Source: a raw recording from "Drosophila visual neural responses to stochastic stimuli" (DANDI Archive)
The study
The authors alter ion channel expression in single cell types of the Drosophila motion-detection circuit and ask how the timing of excitatory and inhibitory inputs sets the speed tuning of motion detection. T4 (light edges) and T5 (dark edges) are direction-selective; T4 receives excitation from Mi1 and Tm3 and inhibition from Mi4 and CT1.

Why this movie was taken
It is one of many recordings comparing manipulated flies with genetic controls, not chosen for what it shows. This living female overexpresses the potassium channel slowpoke in Tm3; T4 and T5 carry GCaMP6f (brighter when calcium rises). Two-photon imaging of the optic lobe, 930 nm. Left: fluorescence, fixed contrast. Right: dF/F against each pixel's 25th percentile in this clip, black -40.4% to white +612.4%, dim pixels damped. The clip covers 0 to 59.69 s, raw frames 1-780 of 12762, 4 averaged per frame (about 0.31 s, assuming 13 Hz; the series header says 3 Hz), smoothed and enlarged 2x. The session used visual stimuli, but what was shown and when is not stored. Stripes or uniform flicker are probably stray stimulus light. Stored frames appear motion-corrected, so black margins and jumps can occur; bleaching is uncorrected. Scale not recorded; picture may be rotated or mirrored.

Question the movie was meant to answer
When and where, if at all, does T4/T5 calcium change during a visual stimulus session in a fly with slowpoke overexpressed in Tm3?

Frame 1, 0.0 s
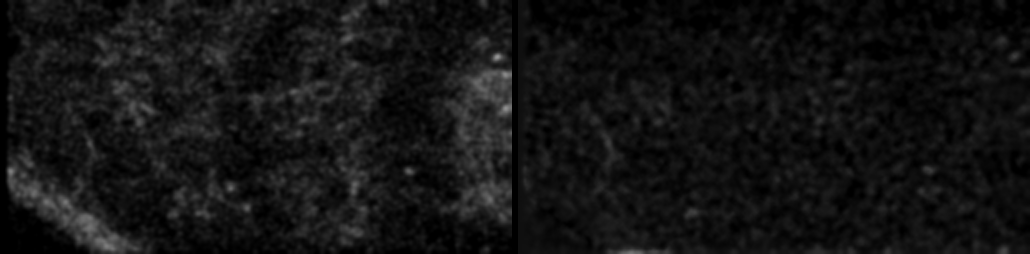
T4 and T5 neurons are the fly's first strongly direction-selective cells for moving light and dark edges. T4 dendrites lie in the innermost medulla and T5 dendrites in the outer lobula; both send axons to the lobula plate, where four layers each represent one direction of motion. A T4 cell compares inputs from neighbouring points in space: in EM reconstructions, excitation from Mi1 and Tm3 reaches the middle of the dendrite, while inhibition from Mi4 and CT1 arrives at its base, on one side (PMC6338461). Its preferred speed therefore depends on the relative timing of these inputs. Here Tm3 carries extra slowpoke, a calcium-activated potassium channel, which probably repolarises Tm3 sooner and alters its drive to T4. T5 gets its main input from other cells, so any effect there would be less direct.

At the start, T4/T5 calcium is mostly near baseline. GCaMP6f faintly outlines mottled neuropil between a brighter band at one corner and a brighter mass at the opposite edge, which probably reflects denser labelled processes or higher resting fluorescence rather than activity, since neither stands out in dF/F. Which neuropil is which cannot be settled from this frame. Only a thin neurite-like strand near the band is slightly above its baseline, perhaps spontaneous activity in one process; the sliver at the frame's border is more likely a motion-correction effect.

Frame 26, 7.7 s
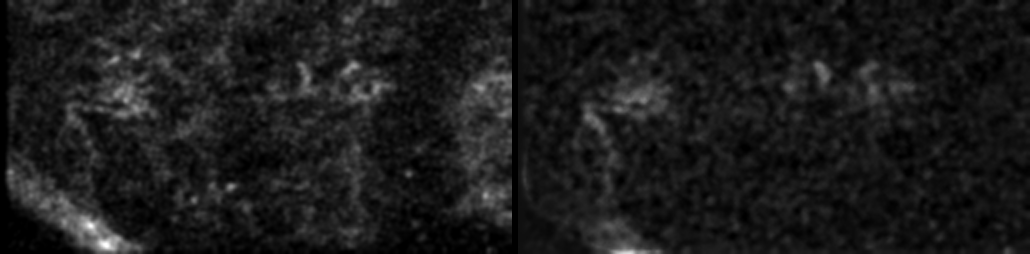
Calcium rises together in several sparse groups of T4/T5 processes, after seconds of weaker, brief activity. Within the first second the tufted arbor, the curved neurites and the corner band rise weakly at 0.3 s and fade. A looped group of boutons near the band and a short strand deeper in the neuropil then flicker more than once, mostly together, up to about 4.6 s, and a forked process is raised from 3.7 to 4.6 s. All are near baseline by 6.8 s. At 7.7 s the tufted arbor, the curved neurites running from it toward the corner band, and the nearest part of that band all rise in dF/F, while separate arbors light up deeper in the neuropil at a similar level.

One reading is that the band holds T4 dendrites and the tufts are axon terminals in the lobula plate, active at matching retinotopic positions. Background in the unlabelled corner begins to rise at about the same moment, probably stray stimulus light, so the eye may now be seeing a brighter scene. A light edge entering the view would explain both, and the weak joint rise at 0.3 s may be a response to the session starting. The opposite mass stays near baseline, so the neural rise is not global.

The strand seen at 0 s lies along these neurites, supporting a real process. The border sliver may also be partly activity, since the adjoining band now brightens.

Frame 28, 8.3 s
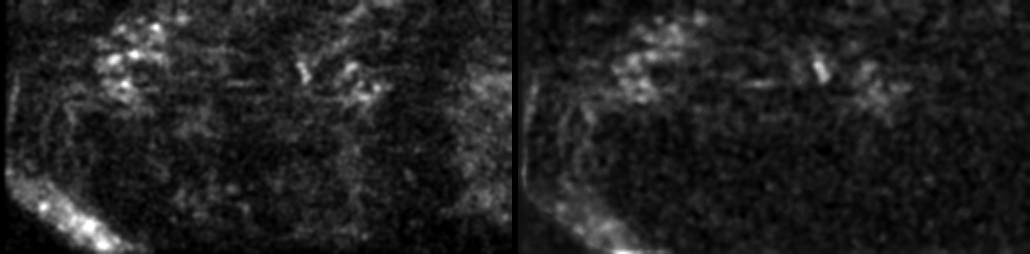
Calcium activity spreads from the active T4/T5 processes into neighbouring ones, as expected if an edge is crossing the retinotopic map and driving cells in turn. In the tufted arbor, the part nearest the curved neurites leads at 7.7 s. Bouton-like spots farther from the corner band join by 8.0 s, and more beyond them by 8.3 s, while the first part stays raised, partly because GCaMP6f decays slowly. The band's dF/F rise also extends along its length, and fainter outer neurites join the inner strand. This matched progression strengthens the dendrite-to-terminal reading, though a spontaneous wave or slight tissue movement could contribute.

The deeper arbors do not follow one sweep: one patch peaks near 8.0 s and then weakens, a short process beside it stays bright, and a thin neurite appears at 8.3 s. They may be cells with other receptive fields or preferred directions.

The border sliver is now a slanted line in raw fluorescence too, so it is more likely a neurite than a motion-correction effect.

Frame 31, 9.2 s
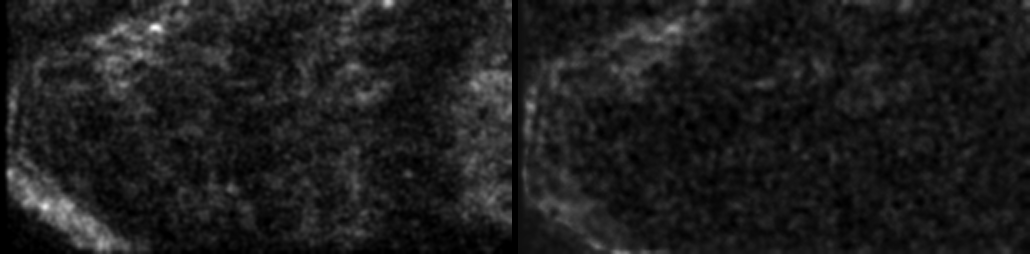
The T4/T5 processes that responded first lose their calcium while activity moves on to their neighbours. In the tufted arbor, the part nearest the curved neurites is already fading at 8.6 s, while the boutons farthest from the corner band peak. These then dim but do not return to rest: at 9.2 s they still hold a little over half of their peak rise, along the side facing the field edge. The early drop over about half a second probably combines calcium clearance with GCaMP6f's own decay.

The band and its neurites shift in step. The end of the band that rose first falls to under a third of its peak by 9.2 s, while its other end, beside the outer neurites, keeps climbing. The inner curved neurites fade as the outer ones strengthen, in raw fluorescence as well as dF/F, with no in-plane displacement large enough to explain it. This looks like a column-by-column shift from one set of T4 dendrites and axons to the next, as expected if an edge is crossing the retinotopic map. A spontaneous wave remains possible.

The deeper short process also declines, but the thin neurite beside it holds until 8.9 s, so it is probably driven separately.

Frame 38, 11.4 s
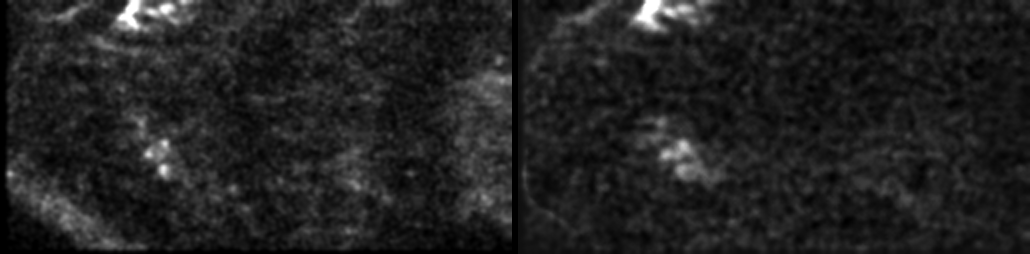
Activity carries on from the tuft into T4/T5 processes at the edge of the field, where a stronger calcium response builds. The boutons still active at 9.2 s lead directly into it: those next to them are moderately active at 9.5-9.8 s, climb sharply by 10.2 s and stay near the top of the dF/F range through 11.4 s. Holding for about a second suggests continued drive rather than GCaMP6f's decay alone.

The outer curved neurites are at their strongest at 9.8-10.2 s, and the end of the corner band from which they arise is still raised then, after the rest of the band has quietened. These are probably the axons and dendrites that feed the edge arbor, so the sweep along the band is matched by a sweep across the terminals. Both fade by about 11 s while the arbor stays bright, so some of its dendrites may lie beyond the field or out of plane.

A separate cluster of bouton-like spots deeper in the neuropil switches on at 11.1 s and grows by 11.4 s while the first is still active. These are probably cells with a different receptive field or preferred direction, recruited later. Background in the unlabelled corner, probably stray stimulus light, has kept rising throughout, which fits an edge still brightening more of the view.

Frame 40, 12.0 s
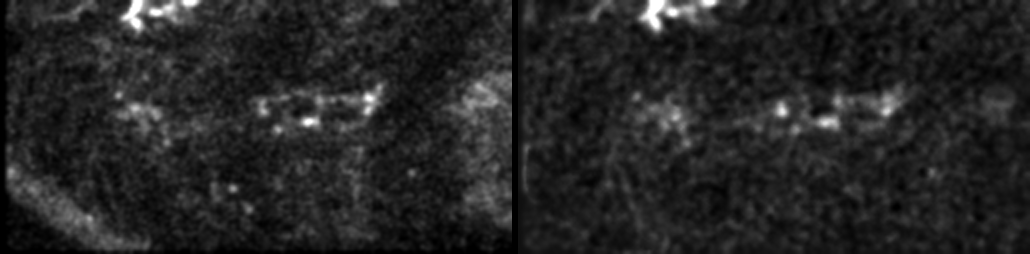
Calcium activity moves on from one T4/T5 group to another while the arbor at the edge of the field stays strongly active. Within the deeper bouton cluster, the spots nearer the corner band fade by 11.7 s as those farther from it peak; the whole cluster then weakens by 12.0 s. This order is consistent with an edge driving neighbouring cells in turn, though a small focal shift could also change which boutons are seen.

At 12.0 s, a row of bouton-like spots joined by thin strands lights up between the cluster and the opposite mass, where only one weak spot showed at 11.7 s. The near-simultaneous rise along the row suggests shared input, perhaps from an edge lying along its receptive fields, or one widely branched arbor. Spontaneous activity remains possible.

The edge arbor has been high for about 1.5 s, strengthening the case for sustained drive there. Thin neurites beside the cluster brighten faintly at 11.7 s, then weaken, and a faint patch in the opposite mass at 12.0 s is only tentative activity.

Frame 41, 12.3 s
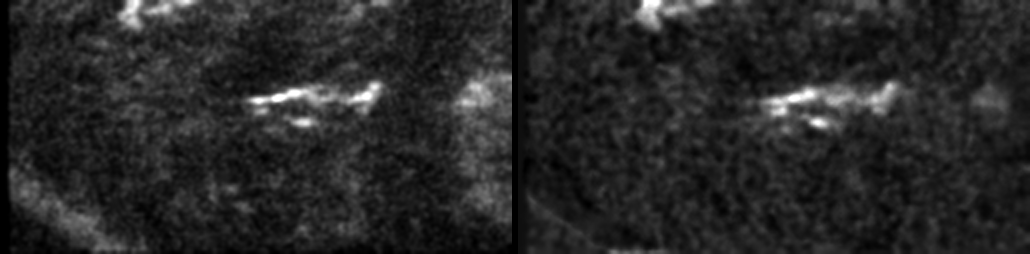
The row of T4/T5 processes strengthens and fills in: calcium now runs almost continuously along a strand where separate bouton-like spots stood at 12.0 s. The end nearer the earlier cluster gains most, while the far end stays moderately raised and a separate bouton below remains bright. The rise therefore does not simply continue away from the corner band. More likely, several neighbouring terminals, or one branched arbor, share drive that is still building. If these are axon terminals, their alignment could reflect a single lobula plate layer, but that is a guess. A small focal shift could also bring more of the strand into the plane.

The earlier cluster has returned close to baseline, so activity has passed from it to the row. The edge arbor remains active but shows less of its extent, through calcium decline, movement out of the field, or both. The faint patch in the opposite mass persists in dF/F, making real activity there more likely. The thin line along the corner band probably reflects tissue movement.

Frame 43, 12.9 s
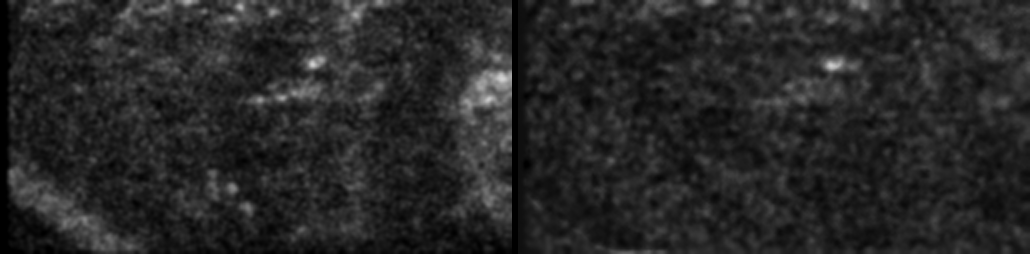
The row of T4/T5 processes loses its drive and calcium falls toward baseline within about 0.6 s, too fast for strong excitation to be continuing. The far end and the separate bouton drop first, by 12.6 s, while the end nearer the earlier cluster, which gained most at 12.3 s, fades last and leaves only a weak trace at 12.9 s. The row's beads keep their places in raw fluorescence, so calcium decline explains this better than focus alone. The edge arbor also dims over this interval, ending a response of nearly three seconds.

One bouton-like spot between the row and the field edge starts faintly at 12.6 s and strengthens by 12.9 s, probably a different cell or branch driven later. A single spot cannot separate a moving edge from spontaneous activity.

Three spots toward the corner band are clear in raw fluorescence but not in dF/F, so they are probably resting boutons. Part of the opposite mass stays raised: above the local background it still holds about 60% more fluorescence than at rest, close to its 12.3 s level, and a neighbouring end of the mass is joining. Local calcium there is therefore likely, although which processes the mass contains is unknown.

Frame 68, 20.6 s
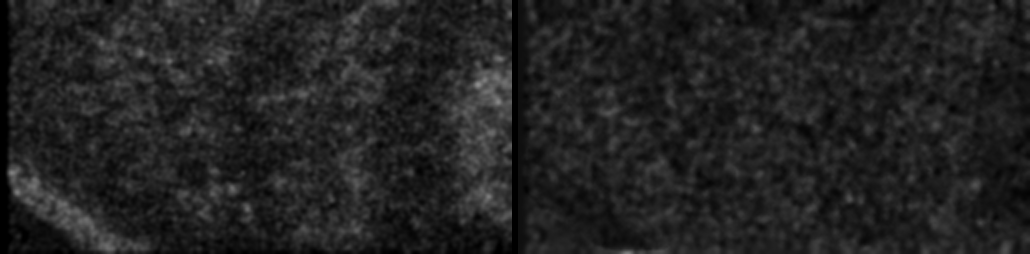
The T4/T5 processes fall quiet and stay near baseline, probably because the scene is now bright but still. Background in the unlabelled corner reached a high plateau by about 13 s and stays there to about 20 s; as stray stimulus light it suggests that the display remains lit, so the quiet is not explained by the stimulus being switched off. T4 and T5 respond to moving brightness changes, light for T4 and dark for T5 (PMC5582866), and a steady field should give them little drive.

The bouton last active at 12.9 s has nearly lost its dF/F signal by 14.2 s. A small patch at one end of the opposite mass is the exception: its fluorescence above background is about doubled near 13.5-13.8 s and declines by 15.4 s, so local activity there is likely.

From 16.6 to 20.6 s no group shows a clear rise. The strand of the former row is still faintly visible in raw fluorescence, so a complete loss of focus does not explain the silence. The spots near the corner band also persist without dF/F, supporting resting boutons. Such quiet favours an edge-driven earlier burst over continuous spontaneous activity, but it cannot be attributed to slowpoke in Tm3 from this fly alone.

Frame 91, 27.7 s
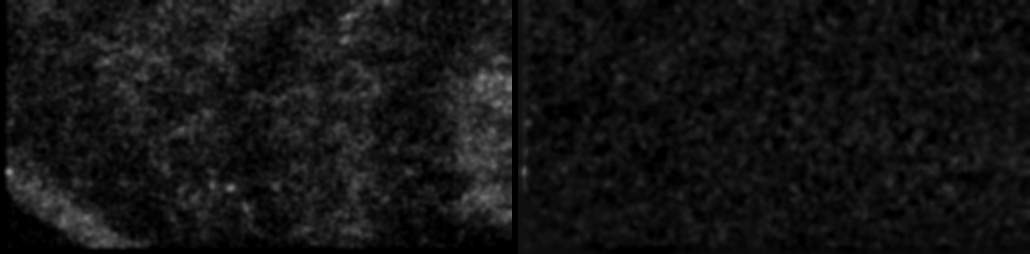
The T4/T5 processes resume activity after the quiet spell, with calcium passing from one sparse group to another. Background in the unlabelled corner falls from about 21 s and reaches its low level by about 25 s, probably because the display is going dark, so these responses coincide with dimming. T5, the dark-edge cell, is the likelier source, and the corner band, read as T4 dendrites, shows almost no rise.

Boutons near the field edge toward the opposite mass are active from 21.5 to 22.5 s. At 23.1 s a looped group of swellings near the corner band saturates dF/F, while a short strand deeper in the neuropil rises moderately. By 23.4 s activity extends from the loop along the beaded line where the cluster was active at 11.1-11.4 s, and at 23.7 s the loop is fading while a bouton farther along is bright. A deeper row then rises at 24.0 s. This ordered passage is consistent with an edge crossing successive receptive fields. The same line therefore responds to brightening and dimming, as expected if T4 and T5 terminals intermingle in one layer.

The loop's signal is nearly gone by 24.0 s, a brief, intense drive to a few terminals. Curved neurites near the field edge are moderately raised at 23.4-24.6 s. Small patches follow at 25.5-26.5 s, then quiet at 27.7 s. Spontaneous activity could still account for some of the scattered sites.

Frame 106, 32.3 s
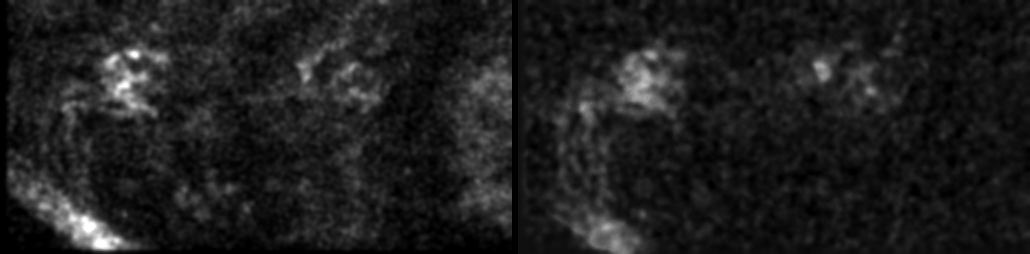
T4/T5 processes go from quiet to a strong, coordinated calcium response within about a second. From 27.7 to 31.4 s they stay near baseline, apart from one short forked process that rises weakly between 28.6 and 30.2 s. The tufted arbor shows a faint first rise at 31.7 s. By 32.0 s the tuft, the curved neurites and one end of the corner band are clearly raised together, and by 32.3 s two neighbouring patches deeper in the neuropil follow. The opposite mass stays near baseline, so the calcium rise is local.

Background in the unlabelled corner, probably stray stimulus light, leaves its dark level within about half a second of this onset. It did the same at 7.7 s, so the display is probably brightening again, and a light edge reaching the same receptive fields is the simplest cause. The diffuse light alone cannot produce the sharp rise confined to these processes.

The pattern resembles the 7.7 s event, about 24 s earlier, and the band's renewed participation strengthens the dendrite-to-terminal reading. Because the brightening favours T4 over T5, it also supports the band being T4 dendrites. The deeper patches may be terminals tuned to another direction, with dendrites out of plane.

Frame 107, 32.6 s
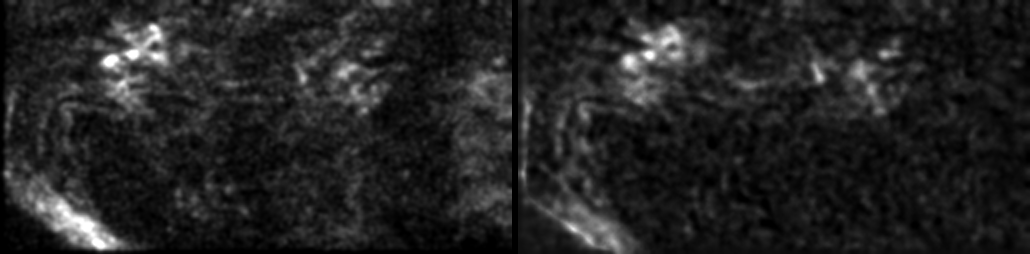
Calcium activity shifts within the tufted T4/T5 arbor in the same order as in the 7.7-8.3 s event. The boutons farther from the corner band rise to the brightest dF/F in the arbor, while the part nearest the curved neurites drops to a moderate level. The outer curved neurites and the slanted border neurite also stand out, and the band's rise reaches farther along its outer edge.

Among the deeper arbors, the first patch narrows to a short process, its neighbour gains several active boutons, and a thin neurite appears between them and the tuft, again much as at 8.3 s. Repeating this order at both sites about 24 s later favours a recurring stimulus, such as an edge crossing the same receptive fields, over independent spontaneous events. A stereotyped spontaneous wave is less likely but not excluded.

Slight tissue movement probably sharpens some boutons and adds to the outline along the band, so the size of these gains is uncertain.

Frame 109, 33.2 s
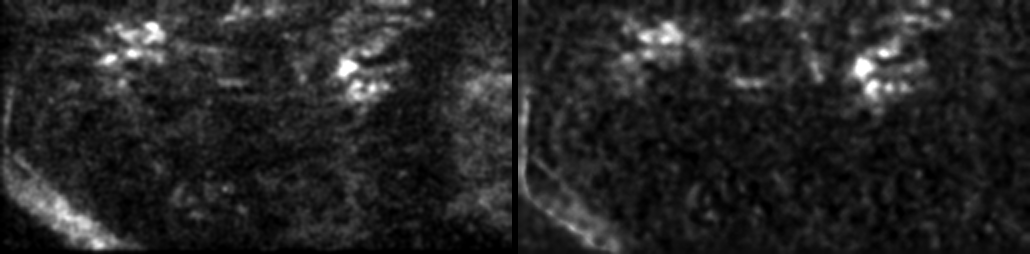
Calcium drive builds in the deeper T4/T5 bouton cluster while the tufted arbor is still active, and the cluster becomes the most active site. A large swelling on the cluster's tuft-facing side nears the top of the dF/F range by 32.9 s, along with a neighbouring patch toward the field edge. The row of boutons on its other side follows by 33.2 s while the swelling stays high. Raw fluorescence rises there too, so calcium entry into terminals recruited in turn is likely, though tissue movement may sharpen the boutons.

In the tuft, the part nearest the curved neurites fades first and the farther boutons persist, as in the 8.6 s decay. The inner curved neurites and the end of the band that rose first weaken, while the band's other end and the outer neurites are still raised, so activity is shifting along the band as it did at 8.6-9.2 s. The cluster's climb does not follow any one part of the band, so its dendrites may lie elsewhere or out of plane. The short process beside the cluster fades by 33.2 s, suggesting separate drive. More boutons join near the field edge.

No such strong cluster rise was noted at 8.3-9.2 s, so the repeat is only partial: a recurring stimulus remains plausible, but responses vary.

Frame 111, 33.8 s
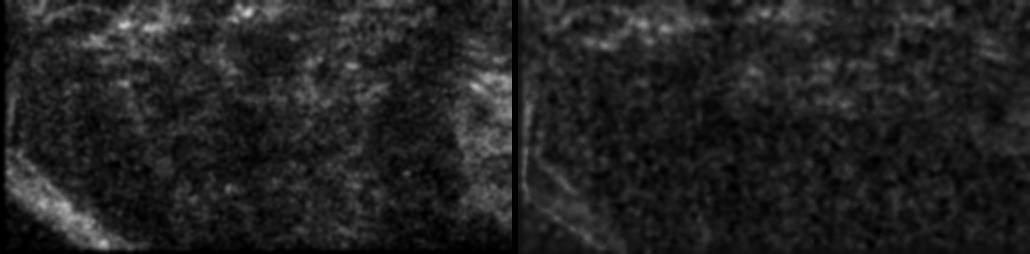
The first groups of T4/T5 processes lose their drive, but the response as a whole has not ended. By 33.5 s the deep bouton cluster has dropped in place: its large swelling stays brightest, while the row beside it falls to a weak trace. The tuft, the short process and the thin neurite weaken in the same step. The resting boutons near the corner band are still in view then, so this first fall is mostly calcium clearance, within the limits of GCaMP6f's decay.

By 33.8 s the cluster is near baseline, but the tuft's boutons nearest the field edge still hold about 40% of their peak rise. The outer curved neurites and the end of the band beside them also stay raised while the end that rose first fades, much as at 9.2 s. Background in the unlabelled corner is still climbing, so the display has probably not stopped changing; an edge that has left these receptive fields is a better explanation than the stimulus ending.

The neuropil's texture and the opposite mass's margin look different at 33.8 s, so a focal shift may exaggerate the cluster's last drop, and the faint new streaks in the mass are weak evidence of activity.

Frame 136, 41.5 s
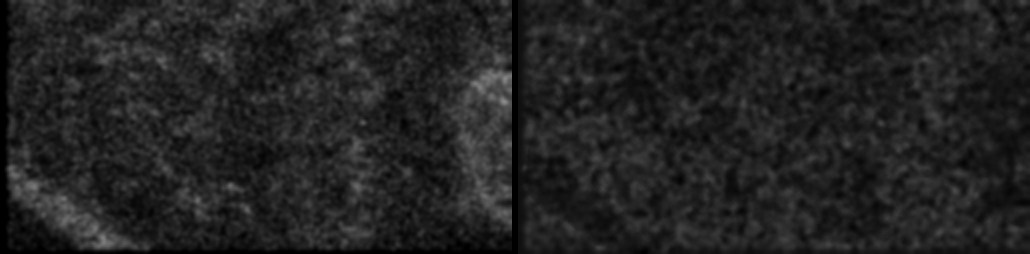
Calcium passes on to further T4/T5 groups, and then the processes fall quiet. At 34.2 s a row of boutons deep in the neuropil lights up, overlapping the one active at 12.0-12.3 s, together with a small patch in the opposite mass, as then. By 34.5 s the row breaks into separate boutons, with one just below it brightest, and at 34.8-35.1 s activity appears in boutons nearer the corner band and a short strand beyond them. This ordered passage through neighbouring terminals fits a moving edge.

The arbor at the field edge joins at 34.2-34.5 s, about two and a half seconds after the tuft's onset, peaks near 35.4 s and is lost by about 37 s, with a neurite running from it toward the curved fibres. The earlier edge response had a similar lag, so a stimulus recurring about every 24 s is more plausible, though two cycles cannot prove it. The row, however, came about two seconds after the edge arbor's onset before and at about its onset now, so not every group keeps a fixed delay.

Weak patches remain along the field edge nearer the opposite mass at 37.2-37.5 s. By 40.3-41.5 s no group is clearly active. Background in the unlabelled corner is again high and steady, as in the earlier pause, so the display is probably lit without moving edges, although focal drift may hide weak sites.

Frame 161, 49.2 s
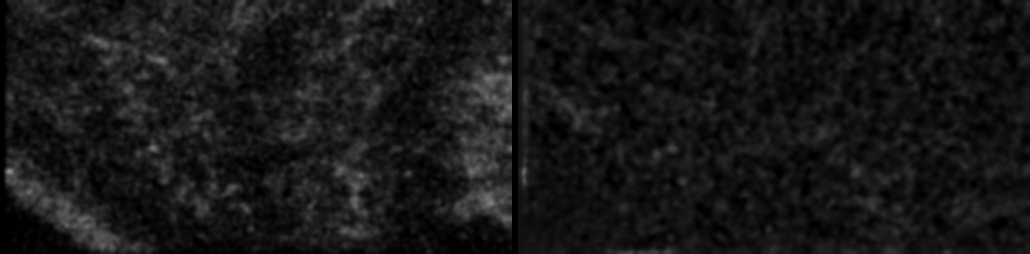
A T4/T5 process, or a few closely bundled ones, responds intensely as the display probably darkens. From 41.5 to 45.5 s no group rises clearly; the boutons near the corner band sharpen in raw fluorescence at 44.0 s with only a weak dF/F trace, probably mostly focus. Background in the unlabelled corner then falls, as it did after 21 s. At 46.5-47.1 s a branched, looped terminal deep in the neuropil nears the top of the dF/F range, and a thin neurite, probably its axon, runs from it toward the corner-band side past a fainter tuft of processes. Both stand out in raw fluorescence while the surroundings stay dim, so this is local calcium entry rather than stray light.

The signal is gone by 47.7 s. From 47.1 to 47.7 s the tuft, the bent neurite and one end of the band rise weakly, to less than half of their 32.3 s response, so the pathway that responds strongly to brightening is not entirely silent here. Weak streaks near the field edge and deeper then fade by 49.2 s.

The same deep site rose more weakly at 24.0 s, also during dimming. A dark edge driving T5 is therefore a reasonable explanation, with responses that vary between repeats, although a spontaneous event in one cell is not excluded.

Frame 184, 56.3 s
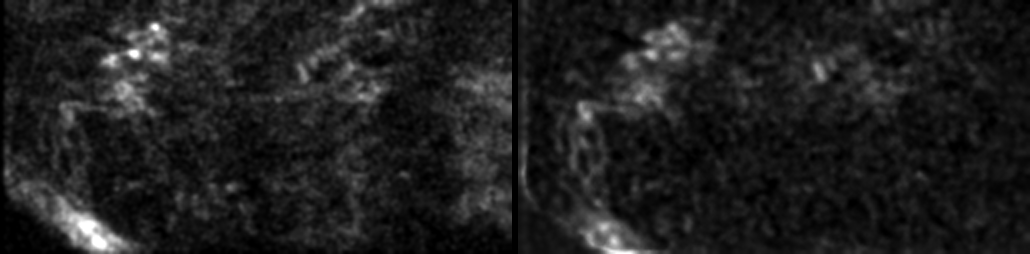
The T4/T5 processes go from near silence to a third strong, coordinated response in the same places. Until 55.1 s only a short forked process deeper than the tuft is clearly active: it is faint from about 50.2 s, highest at 52.6-53.5 s and lost by 55.1 s. The same process was weakly raised at 3.7-4.6 and 28.6-30.2 s, each time while the background was dark, so it may be driven at a late point in each cycle.

By 56.0 s calcium is raised in the near part of the tufted arbor, the curved neurites and one end of the corner band, and by 56.3 s more boutons join with patchier activity deeper. The active fibres trace a nearly continuous path from band to tuft, further supporting T4 dendrites linked by their axons to lobula plate terminals. The opposite mass shows no dF/F rise, so the response stays local, though its changed texture suggests some focal shift.

Onsets near 7.7, 32.0 and 56.0 s are about 24 s apart, and each comes as background in the unlabelled corner starts to climb from its dark level. If that is stray stimulus light, a recurring light edge is by far the likeliest cause and a free-running internal rhythm is unlikely. Any slowpoke effect still needs controls.

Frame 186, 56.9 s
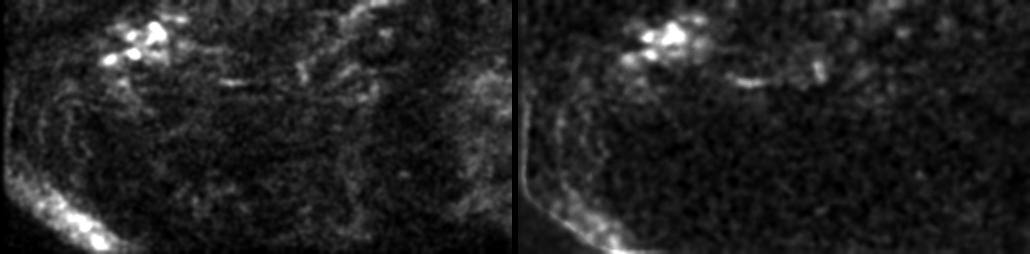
The tufted T4/T5 arbor repeats its internal sequence a third time, as calcium drive passes from the part nearest the curved neurites to the boutons farther from the corner band. By 56.6 s those boutons climb to the top of the dF/F range while the near part weakens. By 56.9 s the near part has lost about a third of its peak rise, and the farthest boutons are the brightest. The fibres match: the bent inner neurite fades while outer ones strengthen, and the band's rise spreads along its length, with the middle of the band highest at 56.9 s and its outer end still climbing.

The thin neurite deeper than the tuft switches on at 56.6 s, again just after tuft onset, and the short process beyond it stays raised. Such a fixed order and delay in the same processes favours a repeated edge crossing the same receptive fields. A stereotyped internal wave is less likely but possible, and slight tissue movement may exaggerate the fading of the fine neurites.

